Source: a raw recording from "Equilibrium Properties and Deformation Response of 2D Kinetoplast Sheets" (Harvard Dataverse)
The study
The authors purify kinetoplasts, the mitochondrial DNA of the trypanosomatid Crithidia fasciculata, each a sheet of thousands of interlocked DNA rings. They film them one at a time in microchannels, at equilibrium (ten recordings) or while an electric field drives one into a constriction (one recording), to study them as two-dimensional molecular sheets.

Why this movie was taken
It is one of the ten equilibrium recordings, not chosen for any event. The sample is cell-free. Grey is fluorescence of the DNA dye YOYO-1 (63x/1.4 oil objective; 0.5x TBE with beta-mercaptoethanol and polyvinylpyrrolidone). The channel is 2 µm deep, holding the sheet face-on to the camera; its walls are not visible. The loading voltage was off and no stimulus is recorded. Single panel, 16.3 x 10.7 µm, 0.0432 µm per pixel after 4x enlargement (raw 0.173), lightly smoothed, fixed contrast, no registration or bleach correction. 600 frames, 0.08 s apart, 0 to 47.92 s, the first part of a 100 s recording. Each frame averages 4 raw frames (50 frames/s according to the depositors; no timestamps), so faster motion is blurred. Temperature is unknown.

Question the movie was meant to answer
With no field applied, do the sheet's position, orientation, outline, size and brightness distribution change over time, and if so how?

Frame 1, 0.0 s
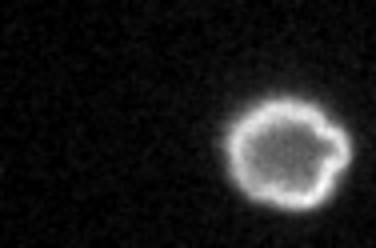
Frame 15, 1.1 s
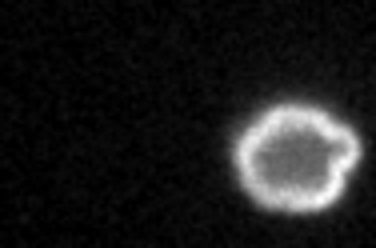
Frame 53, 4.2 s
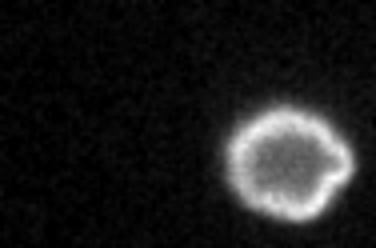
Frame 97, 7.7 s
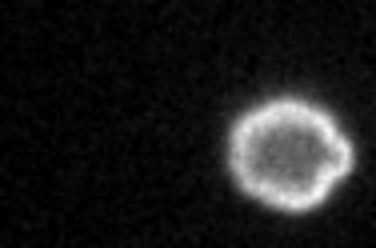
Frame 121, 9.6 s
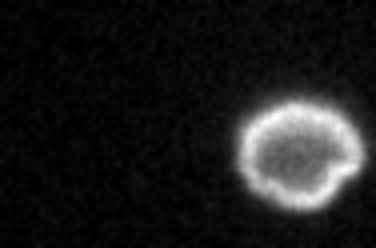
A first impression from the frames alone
A dim arc of the YOYO-1 rim is fixed in the DNA and may mark a division scar or a stretch with different ring topology. Seen: one arc of the margin stays duller than the rest and turns with the notch and lobe through swings of about 45 to 50 degrees. My measurements put it at about 60 degrees wide and a fifth dimmer. It therefore belongs to the network, not to the illumination or the channel. Known: networks enlarge as minicircles are re-attached at the periphery, then divide in two. Nicked circles can take up intercalating dye with less torsional cost than closed circles. Inference: the dim arc could be a former division edge, a gap in the maxicircle-rich border, or a stretch with more closed and fewer nicked circles. Unequal upturning of the margin would also dim it without any DNA difference. The background predicts a rim but not a broken one, and a second sheet in the dataset also has a dim arc.

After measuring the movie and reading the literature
One stretch of the DNA sheet's rim stays dim
In one floating sheet of interlocked parasite mitochondrial DNA, one stretch of the bright border stays about a fifth dimmer in all 600 frames and turns with the sheet, but flat images cannot decide whether it holds less DNA or is simply bent upwards less.

A kinetoplast is the mitochondrial DNA of a trypanosomatid, a sheet of thousands of linked rings. Face-on, the purified sheet has a bright border round a dimmer centre. The first reader said one stretch of that border is duller and belongs to the network.

That holds, in one sheet and 600 of 600 frames. The sheet swings over 54 degrees, tracked from its outline alone, and the dim arc follows with r = 0.98 and slope 0.94. Its border is about 19% dimmer when integrated radially and 23% at the peak, with 56 degrees below 0.9. Synthetic sheets with an even border give 1%; a planted 20% arc is recovered. Other edge definitions and depths keep it at 0.78-0.84. Bleaching, saturation and repeated frames do not explain it. The arc is the deepest of several unevennesses, not a lone gap: away from it the rim still falls to 0.88-0.92.

Its cause is untested. The decisive tests, height of the margin and an independent DNA label, cannot be run on flat images. The reader's own refutation, that radial integration would remove the arc, did not come true. That favours less DNA there, or a shorter margin. But a toy bowl of even density, with a flatter and shorter stretch of wall, gives similar peak and rim dimming with little haze and a bulge of only 0.06 um, so the lack of a bulge, which I first counted as evidence for lost DNA, is not decisive. The toy falls short in one respect: light in the outer 2.4 um drops to 0.91 at lowest, against 0.81 observed. Against a DNA loss, light summed over whole wedges is about as low elsewhere, where the border is bright.

The other sheets caution against a scar. All 4 of 4 equilibrium sheets opened have a fixed uneven border, but only 1 of 4 has one narrow arc; the others show one broad arc, two roughly opposite arcs, and one weak dip. Two look geometric: a tilted bowl, and a sheet curled about one axis. Buckling in solution is known. A fixed irregular three-dimensional shape is my preferred account (about 60%), a real DNA deficit second (about 30%, including scar or maxicircle gap at about 7%), ring topology remote (about 3%).

The source paper could not be opened, so its figures may show such arcs. The nearest paper opened reports peripheral maxicircles and buckling; the passages read do not analyse brightness round the border by angle. What remains new is that measurement; the biological reading stays open.

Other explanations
1. Real local DNA deficit in the border, cause unspecified (about 30% in all). For: light not recovered by wider or deeper integration (0.78-0.84); 2.4 um band 0.81; wedge light 0.88 of median; sharp flank (about 13% per 10 deg); constant in time. Against: equally low wedges (0.89-0.91) about the mass centroid lie at 270-290 deg, where the rim is bright, so the wedge test is not specific; only 5 toy geometries plus a uniform one were tried; no 3D.
2. Former division edge or gap in the maxicircle-rich border (about 7%, within rival 1). For: maxicircles are enriched at the periphery (PMC12604670). Against: no cell-cycle information; of 4 sheets, M24 has two arcs and M9 almost none. From recalled, unchecked copy numbers maxicircles are only about 10% of the DNA, so a gap would not readily remove 19%.
3. Stretch with more closed than nicked rings (about 3%). For: intercalator binding depends on ring topology (PMC10783501, abstract only). Against: untested here, nothing points to it.
4. Illumination, channel, bleaching, noise or outline artefact (under 2%): excluded.
5. Simple defocus of one side (under 5%): M24 frames 54-90 show what it looks like; the arc has no extra haze.

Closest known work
Nearest, PMC12604670 (passages opened): YOYO-1-stained C. fasciculata kDNA; maxicircles enriched at the periphery, major minicircle class mildly depleted at the rim, buckled shape in solution. Same: material, border composition, buckling. Differs: distance from edge pooled over 13 networks; the passages read do not analyse angle round the rim.
PMC6029474 (passages opened): AFM review; more DNA superimposed at the periphery (to 10.5 nm, middle 3.5 nm). Differs: dried networks; no angular gap in the passages read.
PMC7810991 (passages opened): kDNA condensation and maxicircle depletion; no rim gap in the passages read.
PMC10783501 (abstract only): topology-dependent intercalator binding; not kinetoplasts.
PMC6955370 (source, could not be opened).
Left as new, subject to the unread source paper: the angle-resolved measurement that rim unevenness is fixed in the sheet, 4 of 4 sheets.

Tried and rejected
- Lab-fixed illumination or channel effect: rejected.
- Outline or noise artefact: rejected by uniform and planted synthetics and by an edge set locally at each angle.
- Bleaching, repeated frames, saturation: rejected.
- Averaging and excerpting: the 4-frame averaging blurs radially but an integral over the margin largely survives blur, and the arc is present in every frame, so neither it nor using the first 48 of 100 s made the arc; later behaviour is unknown. Projection to a flat image could have produced it, in part or whole, and is the preferred account.
- Absence of a bulge as evidence of lost DNA: dropped after the toy model.
- Wedge mass as a test of DNA loss: not specific.
- Whole-sheet tilt for the main sheet: only half the angular power is first-harmonic, sharp flanks.
- Rim excess over plateau in M9: unreliable because of folds. Field-driven movie: not registered.
- Searches for angular rim gaps, division scars and nicked-ring maps gave no direct match.

